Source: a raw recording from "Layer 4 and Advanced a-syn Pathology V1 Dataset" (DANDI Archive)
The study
Alpha-synuclein preformed fibrils, which seed Lewy-like aggregates as found in Parkinson's disease and Lewy body dementia, were injected into mouse primary visual cortex (V1), and neuronal calcium was later imaged there in vivo. The collection covers layer 4 (Scnn1a-Cre:GCaMP8s mice, 3-6 months after injection) and advanced pathology (Thy1-jRGECO1a mice, 11-13 months).

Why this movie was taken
It is one of many recordings, not chosen for its content. Live Thy1-jRGECO1a mouse 1223, V1, 11 months after injection; the file does not say whether fibrils or control. The run is labelled DG, read as drifting gratings; stimulus times are not stored. Two-photon imaging of jRGECO1a, a red calcium indicator in excitatory neurons that brightens when they fire; it does not label aggregates. Left: fluorescence, fixed contrast. Right: rise above each pixel's 30th percentile in this clip, 0% (black) to +76% (white); fine speckle is noise, embossed edges are motion. The clip is 150 frames over 59.6 s (raw frames 278-877 of 1500 at 10 Hz, 4 averaged per frame), rigidly aligned (shifts up to 5 px) and smoothed in time and space, so brief events are blurred. Scale not recorded; the view may be rotated or mirrored.

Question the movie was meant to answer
Which cells or spots in this field change in calcium signal during the run, when, and how strongly?

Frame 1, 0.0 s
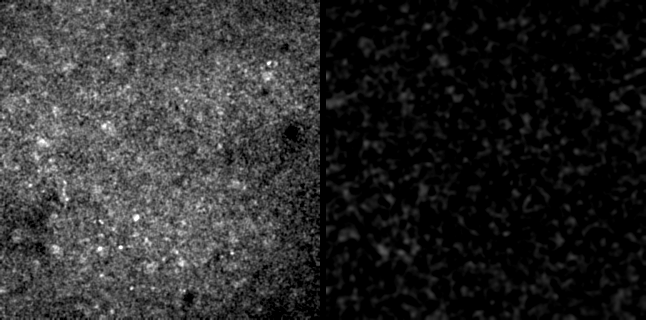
This field is a patch of living primary visual cortex in which Thy1-driven jRGECO1a reports calcium in excitatory neurons, largely pyramidal cells. When such a neuron fires, voltage-gated channels admit calcium, which binds the sensor and brightens it; pumps and buffers then clear the calcium. In V1 of other Thy1-jRGECO1a mice the signal halves within about 0.1-0.2 s of the last response peak (PMC6181368), so a single burst should be gone within a second even after the averaging used here. Drifting gratings normally drive V1 neurons selectively for orientation and direction, so a stimulus should recruit a sparse, changing subset of cells. The wider study asks whether seeded alpha-synuclein pathology alters that activity, but this animal's treatment is not stated and aggregates carry no label here.

At this moment the network looks quiet. Dense neuropil, the mesh of dendrites and axons, supplies the diffuse baseline fluorescence, and the rise map shows only weak noise-like speckle with no soma-sized patch standing clear. A few compact bright spots sit in the baseline without a matching rise, so brightness alone does not mark them as firing; they could be dendrites or boutons in cross-section, or indicator stored in lysosomes, where jRGECO1a is known to accumulate in these mice (PMC6181368). The round dark gaps exclude the indicator and are probably blood vessels cut across, while the broader dim areas may lie beneath surface vessels.

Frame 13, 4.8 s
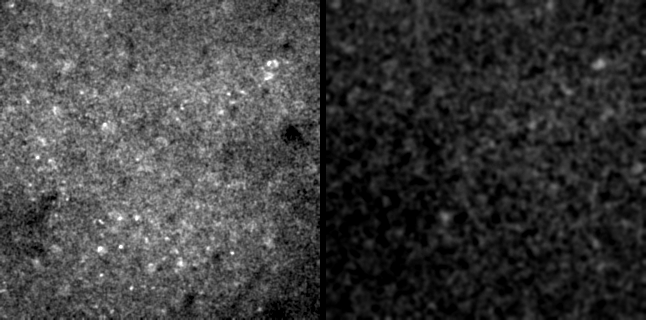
A few sites now raise their calcium one after another while most of the field stays near baseline, the sparse pattern expected when small groups of excitatory neurons fire at different moments. A compact site near the left edge rises sharply by 1.6 s, and a neighbour follows at 2.4 s as the first declines; both are weak by 3.2 s, probably as pumps clear calcium after a short burst. A site in the lower middle peaks around 3.2 s. Another, closer to the centre, peaks at 1.2 s, fades almost to nothing, then recovers to a similar height at 4.0-4.4 s and is dimming now, so it was probably driven twice. The current clearest rise is in the bright cluster at upper right. Without scale, these could be somata or dendrites, and their link to gratings is untested.

The diffuse signal also swells, peaking at 1.2 s, falls to a low at 2.4–3.2 s and is high again now. The dim areas around the vessels brighten in proportion with the rest and the fine static landmarks keep their pattern, so shared neuropil activity explains this better than a change of focus.

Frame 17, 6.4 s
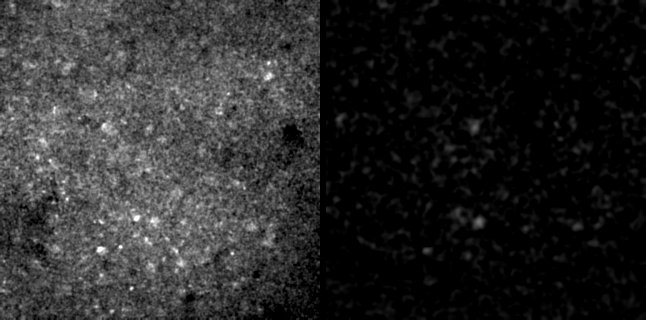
Excitatory activity passes to new sites as the earlier ones fall quiet. The strongest response so far comes from a compact bright spot in the lower left. Its calcium climbs at 5.2 s, nears the top of the rise scale at 5.6 s, stays high at 6.0 s and is almost gone by 6.4 s, probably a short burst followed by clearance. A second site, up and to its right, starts at 5.6 s, peaks around 6.0 s and is fading more slowly. The upper-right cluster loses its rise by 5.6 s. Its ring-like profile at 4.8 s hints at a soma with an indicator-poor nucleus.

The diffuse signal, which peaked at 5.2 s, drops steeply from 5.6 to 6.4 s, four seconds after the first swell did the same. The static landmarks keep their sharpness and positions through this fall, so it is probably a shared neuropil response ending rather than axial motion. The lower-left spot peaks just after the swell and the second site outlasts it, so both are local responses on top of it. Whether gratings drove them is unknown.

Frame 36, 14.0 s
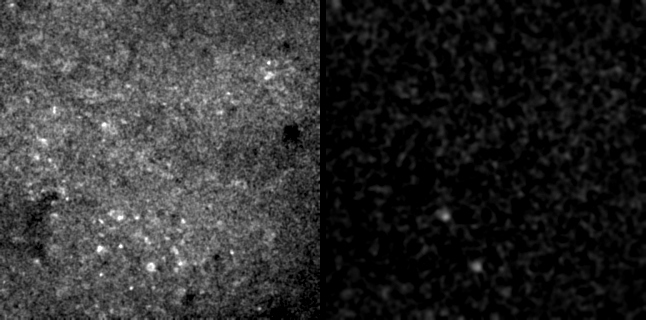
Excitatory activity keeps moving between small, scattered sites rather than spreading, and some sites repeat. Around 7.6 s, separate sites in the upper middle, lower right and bottom rise together, with the upper one strongest; they have faded or nearly vanished by 8.8 s. At 9.2 s a mid-left site and another at lower right rise briefly. The compact lower-left spot that burst at 5.6 s is raised again from 10.4 to 11.6 s, suggesting renewed firing and evidence that it is not merely a static bright deposit. At 12.8 s two sites in the lower field rise together, peak at 13.2–13.6 s and have both fallen to about half by now. The upper one is the near-central site already active at 1.2 and 4.4 s, so it is a repeat responder; the lower one is new, and its rounded profile could be a soma.

The diffuse signal swells again around 9.4 and 13.0 s, the third and fourth swells at intervals of about four seconds. The same rhythm appears in drifting-grating runs from two other mice in this dataset and is missing from a spontaneous run in this animal, so it probably marks the stimulus cycle. Neuropil in mouse V1 is known to answer gratings more reliably than single cells (PMC5519560), which fits a steady shared swell with changing individual cells on top. Stimulus times are still missing.

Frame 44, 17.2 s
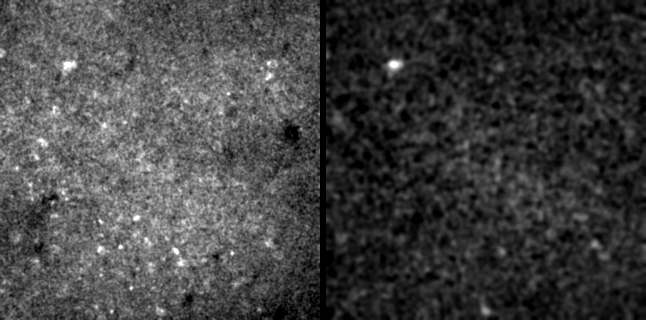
Excitatory activity drops to a low level, then returns with a strong burst at a new place. The lower-field pair loses almost all its rise between 14.0 and 14.4 s, so calcium clears quickly once firing probably stops. From 15.2 to 16.0 s only two weak lower sites stand out. The one farther right holds its modest rise throughout, perhaps through low-rate spiking.

By 16.8 s a compact upper-left site, inconspicuous at 16.0 s, has risen strongly, and it nears the top of the scale at 17.2 s. This fits a burst in one soma or dendrite, with calcium entering faster than it is cleared. Weaker sites also rise at lower right and near the bottom edge.

The diffuse signal swells at the same time, on the four-second rhythm and most strongly in the lower right, as shared neuropil input would cause. The dark area at lower left shrinks simply because it brightens with its surroundings; the fine landmarks do not shift. The upper-left rise far exceeds this background, favouring local firing that coincides with the shared response.

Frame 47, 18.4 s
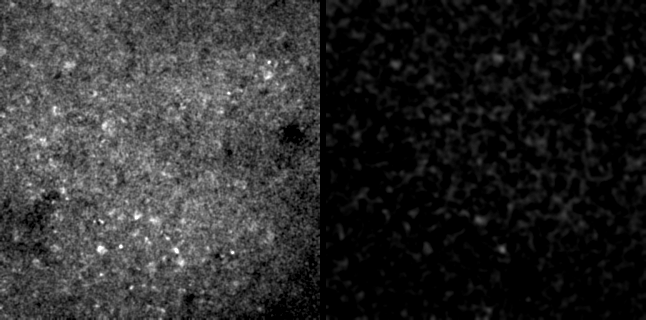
The upper-left burst ends and the local network falls back toward quiet. The site stays near the top of the rise scale through 17.6 s, drops clearly by 18.0 s and is only a faint trace now, so firing probably stopped around 17.6 s and the cell cleared its calcium within about a second. As it declines, a compact lower-middle site, already raised at 17.2 s, brightens at 17.6 s, holds at 18.0 s and is fading now. The lower-left spot, which burst at 5.6 s, rises weakly and briefly at 18.0 s, and a site at the left edge does so at 17.6 s. The bottom-edge and lower-right rises are largely gone by 18.0 s.

The diffuse signal also collapses from 17.6 to 18.4 s, as it has after each earlier swell, while the fine landmarks hold still. This is probably the shared neuropil response ending, and the upper-left decay is real clearance rather than loss of focus. The lower-middle site's persistence at 18.0 s against this fall shows that single cells need not follow the shared signal.

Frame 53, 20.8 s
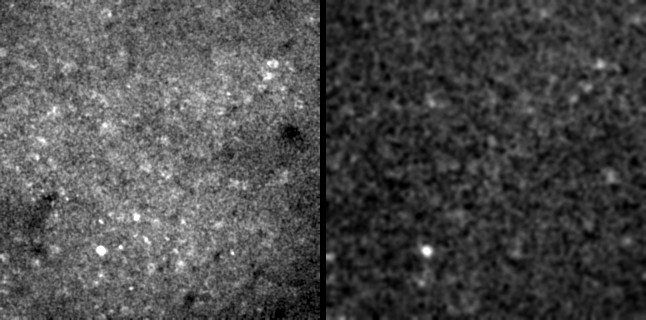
Excitatory activity restarts from near-silence at 18.8 s, recruiting scattered sites in sequence before the broader signal recovers. A near-central site rises at 19.2 s and peaks around 19.6 s; as it fades, a weaker neighbour is clearest at 20.4 s. A rounded site near the top edge climbs from 19.6 s to a peak at 20.0 s and is almost gone now, while a left-side site is raised only at 20.0–20.4 s. The compact lower-left spot, apparently the one active at 5.6 s, climbs from 19.6 s, jumps at 20.0 s and remains at the top of the scale, so its neuron probably keeps firing across several frames.

The diffuse signal swells strongly at 20.4–20.8 s, again four seconds after the last swell, with weak rises in the upper-right cluster. Shared neuropil input, probably stimulus-driven, explains this; the landmarks stay in place. The top-edge site's decay against this swell, and the lower-left spot's earlier onset, show that individual cells follow their own timing within the shared cycle.

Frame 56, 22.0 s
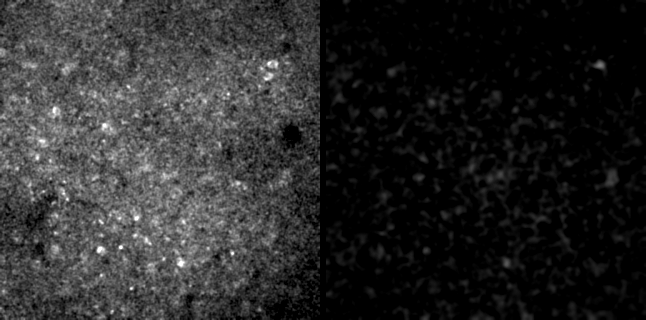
Excitatory activity hands over from the lower-left spot to a row of sites at upper right, then the field falls back toward quiet. The lower-left spot steps down over about a second: still high at 21.2 s, about half-scale at 21.6 s and weak now. Its indicator can fall faster than that, so the neuron probably tapered off with a few more spikes.

Meanwhile, the ring-like upper-right profile, already raised at 20.8 s, strengthens to near the top of the scale at 21.2 s and holds at 21.6 s. Two weaker sites trailing diagonally from it toward the field centre peak with it at 21.2 s but fade sooner. They could be parts of one dendrite or separate neurons sharing input; no continuous process joins them clearly.

The diffuse signal collapses from 21.2 to 22.0 s, the end of a larger than usual swell of the shared neuropil response. The landmarks keep their pattern, so the decays need no help from focus. The ring-like site holding at 21.6 s and still visible now, against that fall, strengthens the case that this is probably a soma with its own calcium activity.

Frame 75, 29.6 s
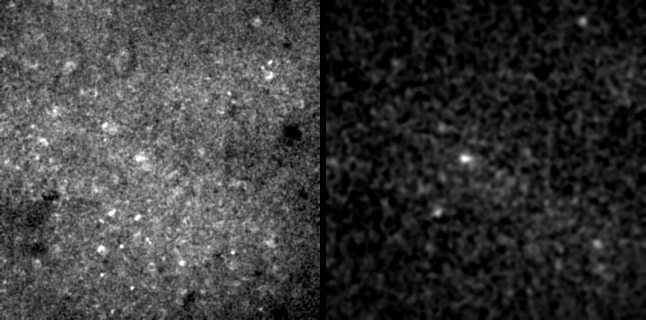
Excitatory activity stays low for about six seconds, with only isolated bursts, then several separate sites light up together. The diffuse signal is lowest from 22.4 to 23.2 s. A lower-middle spot is faintly raised from 22.0 to 24.4 s and again at 28.4 s, perhaps through a few spikes. A left-edge site bursts clearly at 24.8–25.2 s, rising by about half, then is gone by 26.0 s. The compact lower-left spot rises modestly at 27.2 s, and a left-side site peaks at 28.0 s. The upper-right ring has lost its outline by 23.2 s, as falling calcium would explain.

By now a near-central site, inconspicuous at 28.4 s, has risen strongly, with weaker rises below it, near the top right and at lower right. Their separation suggests several neurons firing close together, possibly through shared visual drive, though stimulus times are missing.

The neuropil keeps its four-second rhythm through the quiet stretch, with a weak swell at 24.8 s and a stronger one from 28.8 s to now. The response is therefore variable in size but regular in time, as expected if successive gratings drive this patch unequally. The near-central rise far exceeds the current swell, favouring a genuine burst.

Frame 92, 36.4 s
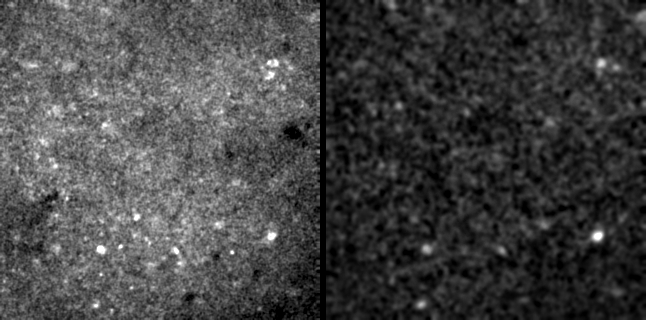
Excitatory activity becomes more vigorous, with different neurons taking turns and a few firing repeatedly. The near-central rise is gone by 30.8 s, when a lower-right cell peaks strongly as a bright ring around a dark centre. That fits a soma with an indicator-poor nucleus, and its calcium has cleared by 32.0 s. A mid-left site rises with it, and an upper-middle site, the one active at 7.6 s, dominates at 32.0 s before fading by 32.8 s. The upper-right ring is active again at 32.0–32.8 s, and the near-central site seen at 1.2 and 4.4 s at 32.8–33.2 s.

The right-hand lower site is raised at 29.6 s and again, more strongly, at 31.2–32.0 s, but the bright rises at 34.0 s and now sit slightly above it while the lower-left spot stays put, so two adjacent cells or processes probably fired in turn. The later one dips at 34.8 s, suggesting separate bursts. The lower-left spot fires again at 34.0 s, stays high to 34.8 s, then falls to about half and begins to recover now.

The diffuse signal keeps its rhythm, with a swell at 33.2 s, a trough at 34.8–35.2 s and a new rise now. The strong local peaks at 30.8 and 32.0 s fall between swells, so these neurons do not simply follow the shared neuropil signal.

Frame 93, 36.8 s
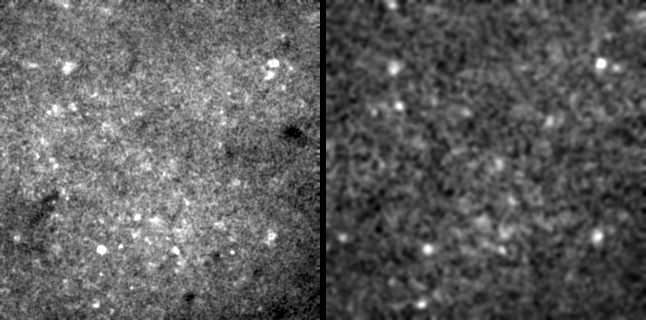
Many excitatory sites raise their calcium together within this single 0.4 s step, a more synchronous recruitment than the earlier turn-taking. An upper-left site, the one that burst at 17.2 s, goes from barely raised to strong, and the bright upper-right cluster, the spot below the upper-left site and the bottom-edge spot all strengthen. Weaker rises appear near the centre, in the lower middle and at the left edge. The lower-left spot, which had declined since 34.8 s, rebounds, probably through renewed spiking.

The lower-right site does not join in: it is still near the top of the scale but its brightest core has begun to shrink, so its burst is probably starting to end.

The diffuse signal swells across the whole field on its four-second schedule, but by far more than before, already well above every earlier swell. The brain also shifts slightly in the plane of view. Running increases visual responses of pyramidal neurons in mouse V1 (PMC5030095), so a stimulus arriving while the animal moved or was aroused could explain both, although no behaviour is recorded here. The weaker rises may be partly this shared swell.

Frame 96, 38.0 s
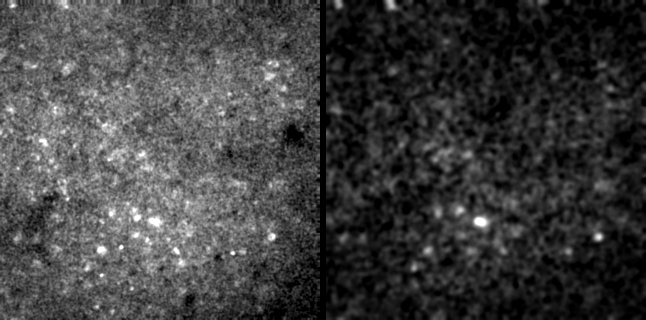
The synchronous episode peaks at 37.2 s, then breaks up, and excitatory activity narrows to one strong lower-middle site. That site goes from moderately raised to the top of the scale by 37.2 s and remains there now, so its neuron probably keeps spiking or received a dense burst. Around it, other lower-middle sites and one at the left edge also peak at 37.2–37.6 s and fade. Two weaker neighbours on its left emerge at 37.6 s and persist; they could be nearby neurons sharing input or parts of the same cell's arbor.

The other sites end at different times. The bottom-edge and upper-right rises shrink first, whereas the upper-left site peaks at 37.2 s, stays strong at 37.6 s and is nearly gone now. The lower-left spot also fades late. The lower-right site drops to about half its height, then brightens compactly again, suggesting renewed firing there or in an adjacent process.

The neuropil signal peaks at 37.2 s nearly 30% above its last trough, against about 10% for ordinary swells. It then falls steeply but only to the height of an ordinary swell peak, so the patch has not returned to quiet. The top-edge streaks mark brain movement, which has been corrected in the plane; the lower-middle and lower-right signals remain compact and local.

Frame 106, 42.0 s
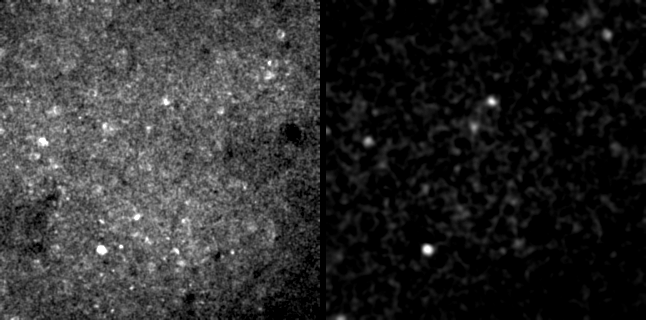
Excitatory activity shifts from brief turn-taking to prolonged signals at a few sites. The lower-middle burst has largely cleared by 38.8 s, when a compact upper-left site, different from the one at 37.2 s, peaks strongly; it is low by 40.0 s. The lower-left spot then climbs steeply and stays at the limit of the rise scale from 39.2 to 42.0 s, with a smaller bright core only in the latest frame. Because this indicator halves within a few tenths of a second and this spot has lost its signal within about a second before, such persistence probably means continued spiking rather than slow clearance.

A small site to its right, already high at 37.2 s, stays raised at 38.8–40.4 s, then decays gradually. A site above the field centre appears at 39.2 s, peaks near 40.0 s and remains raised now. The left-side site flares at 40.0 s, is nearly silent by 40.8 s and has returned, suggesting separate bursts. A site near the top right is emerging.

The diffuse signal stays high from 38.4 to 41.2 s instead of dropping to a trough between swells, and is low only now. Continued brain movement until about 40 s suggests an active animal, which could sustain the neuropil, but that is a guess. The lower-left and central signals outlast the fall, favouring local calcium activity. Prolonged firing alone cannot indicate synuclein pathology here.

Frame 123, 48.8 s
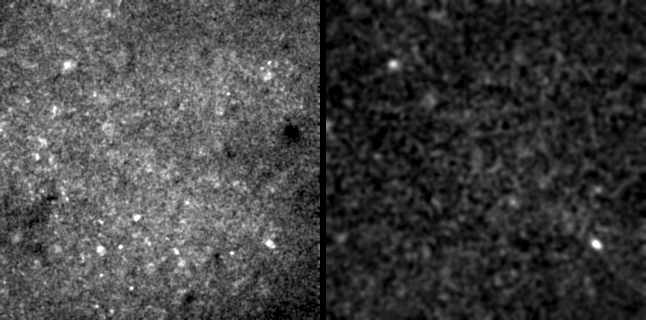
The prolonged signals end, and excitatory activity returns to brief bursts at changing sites. The lower-left spot decays to near silence by 44.0 s, fires again at the top of the scale from 44.8 to 45.6 s and is weak by 46.4 s. That loss of most of its signal within about 0.8 s shows how quickly its calcium can clear, supporting repeated spiking behind the earlier plateau. The site above the centre fades over 43.2–44.4 s. A site near the top edge, the one that peaked at 20.0 s or a close neighbour, bursts strongly at 43.6–44.0 s while the rest of the field is dark.

A bottom-field site is raised from 44.8 to 46.8 s. A site near the left edge, the one active at 25 s, climbs to the top of the scale at 46.8 s. By 47.2–47.6 s a top-right site, still weak at 46.4 s, dominates with a ring-like outline, probably a soma with an indicator-poor nucleus. It has now quieted, while upper-left and lower-right sites rise, the latter to the top of the scale.

The diffuse signal has resumed its ordinary four-second rhythm: lowest from 42.8 to 44.0 s, a swell at 45.2 s, low again at 46.4–48.0 s and swelling now. The top-edge, left-edge and top-right bursts all fall in troughs, so these neurons fired without a strong shared response.

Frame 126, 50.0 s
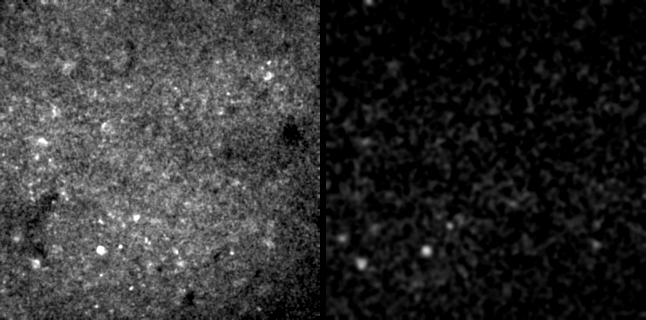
Excitatory activity passes from the upper-left and lower-right sites to a group in the lower left. The upper-left site peaks at 49.2 s, fades at 49.6 s and is almost gone now; the lower-right site holds strongly through 49.6 s and then drops by more than half, as expected if firing stopped and calcium was cleared within a few tenths of a second. A site right of centre in the lower field peaks at 49.2 s and is also nearly gone. The lower-left spot fires again, emerging at 48.8 s, strong at 49.2 s, at the top of the scale at 49.6 s and declining only modestly since. A small site up and to its right appears at 49.6 s and persists, while a rounded site nearer the left edge goes from faint to strong now.

The diffuse signal, which peaked on schedule at 49.2 s, collapses between 49.6 and 50.0 s as each swell has done. The landmarks hold their pattern, so this is probably the shared neuropil response ending and the decays are real. The left-edge site's rise against that fall therefore points to local firing.

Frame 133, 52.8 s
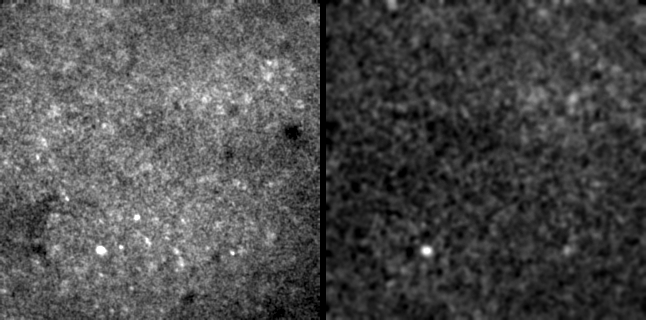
Excitatory activity narrows to one persistent site before the diffuse signal returns. The left-edge site is nearly gone by 50.4 s and the brighter one below it by 50.8 s, probably as firing stops and calcium is cleared. The lower-left spot dips at 50.4 s, recovers at 50.8 s, falls to about half-scale at 51.6 s and is at the top of the scale from 52.4 s to now. Because its calcium has cleared within about 0.8 s before, this probably reflects repeated bursts rather than one slow decay.

A lower-right site builds from 50.8 s to a modest peak at 51.6–52.0 s and fades by 52.4 s; the faint rise now lies to its lower left, so it is probably a different cell or process.

The diffuse signal swells from 52.4 s, on the four-second schedule and already larger than most swells, strongest at upper right, where weak patches emerge. Shared neuropil input probably drives this. Several left-side bright points dim a little at the same time, so a small movement of the tissue may be starting. The lower-left spot was active before the swell, though its latest increase may be partly this shared rise.

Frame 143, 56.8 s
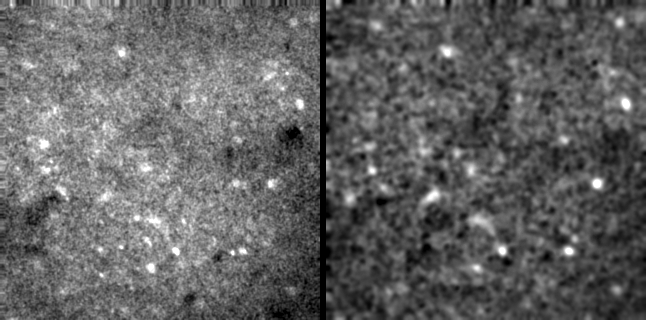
Excitatory activity changes from one dominant site to a group of co-active sites, several of them sustained. The lower-left spot loses its rise between 53.2 and 54.0 s, so its firing probably stopped, while a lower-middle and a lower-right site rise and are strong by 53.6–54.0 s. By 54.8 s the upper-left site that fired at 38.8 s and a pair on the right, below the vessel gap, have joined. The inner member of that pair fades, but the outer one persists. By 55.6 s a site above the gap and another near the bottom are also strong; the bottom one is only starting to decline now, whereas the lower-middle site dips slightly at 56.0 s and recovers, suggesting renewed spiking.

The diffuse signal peaks at 53.2 s and again now, four seconds apart, but stays as high as an ordinary swell in between, so the neuropil never quiets. Over the same seconds the tissue really moves: from 54.4 s the fine landmarks lose much of their usual pattern and streaks mark the top edge. Part of this group may therefore be cells of a neighbouring plane brought into view, and the two elongated rises may be displaced structures rather than active dendrites. The lower-middle site and at least three others had fired earlier, so genuine firing is probably mixed with movement, perhaps in an active animal.

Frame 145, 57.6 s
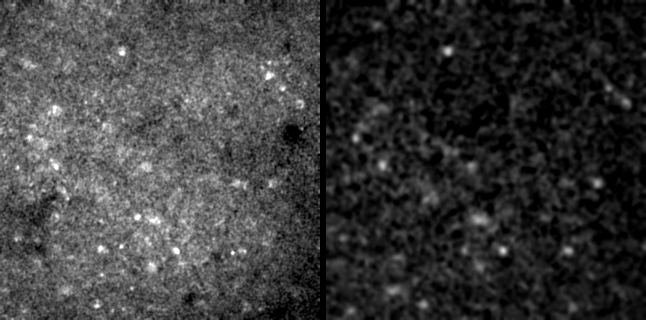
The co-active episode winds down, and excitatory activity falls to a scatter of moderate rises. The upper-left, lower-middle and lower-right sites, and the two on the right above and below the vessel gap, are still well raised at 57.2 s. All drop by 57.6 s, probably as firing slows and calcium is cleared; the upper-left and lower-middle ones stay clearest. The site above the gap dims into a small ring around a darker centre, so it is probably a soma with an indicator-poor nucleus.

Of the two elongated rises, the left one fades, while the central one becomes compact at 57.2 s and persists, so motion probably shaped its stretched form and the case for an active dendrite weakens.

The diffuse signal collapses between 57.2 and 57.6 s, as it does after each four-second swell, so the shared neuropil response is ending. The fine landmarks begin to regain their usual pattern in the same step, so the tissue is also moving back, and part of the near-simultaneous decline may be cells leaving the imaged plane. Weak rises emerge at left and near the bottom against that fall, through new firing or this return.

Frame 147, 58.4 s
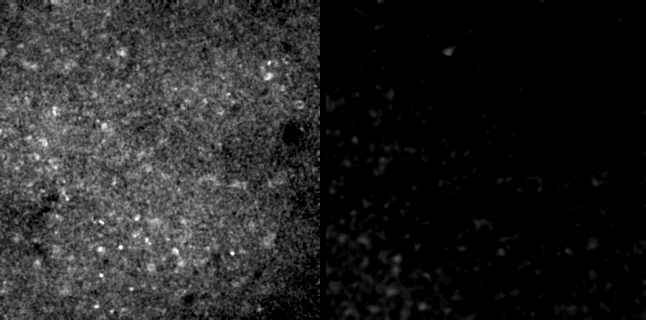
The excitatory network falls to its near-baseline state, with no new burst anywhere. The sites still moderately raised at 57.6 s, at left, centre, lower middle and lower right, have mostly faded by 58.0 s and are barely above baseline now, as expected if firing stopped and the neurons cleared their calcium. The upper-left site keeps the clearest remnant.

The diffuse signal drops to its lowest level of the clip, most completely at upper right, while faint mottled rises remain at lower left. Small bright points sharpen in the lower field without matching strong rises because the tissue has returned to its usual plane: by 58.0 s the static landmarks have regained the contrast they had before the movement. This silence is therefore probably real, a deep trough after the largest swells rather than a loss of focus.

The ring above the vessel gap and the ring-like upper-right cluster remain visible in the baseline with almost no rise. Resting indicator can therefore outline these probable somata, so a ring alone does not show firing.

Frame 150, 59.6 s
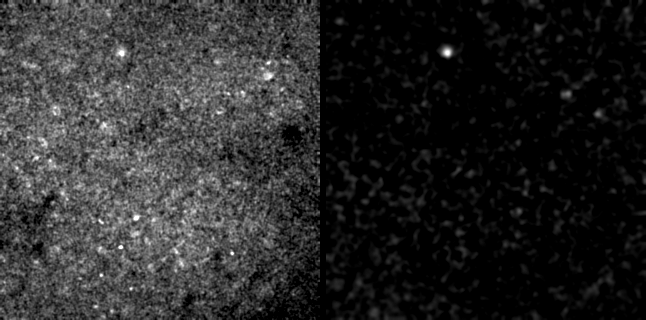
One excitatory neuron or process fires again while the surrounding network stays near baseline. The upper-left site, which also fired at 38.8 s and through 54.4–57.2 s and never fully lost its calcium at 58.4 s, strengthens at 58.8 s and again at 59.2 s, and is now close to the top of the rise scale, compact and rounded. This stepwise climb over about 1.2 s suggests repeated spiking, with calcium entering faster than it is cleared, although temporal smoothing may stretch a more abrupt onset.

The diffuse signal stays low, between two of its four-second swells, so shared neuropil activity cannot explain this rise. The static landmarks hold the pattern they had in earlier quiet periods, so refocusing is unlikely to explain it either. Two weak sites near the upper-right cluster and the gap appear only now and are less certain. The finer speckle across the field is probably noise, as smoothing has fewer frames to average at the clip's end.

The clip ends before this signal decays, and its relation to gratings or synuclein pathology remains unknown.

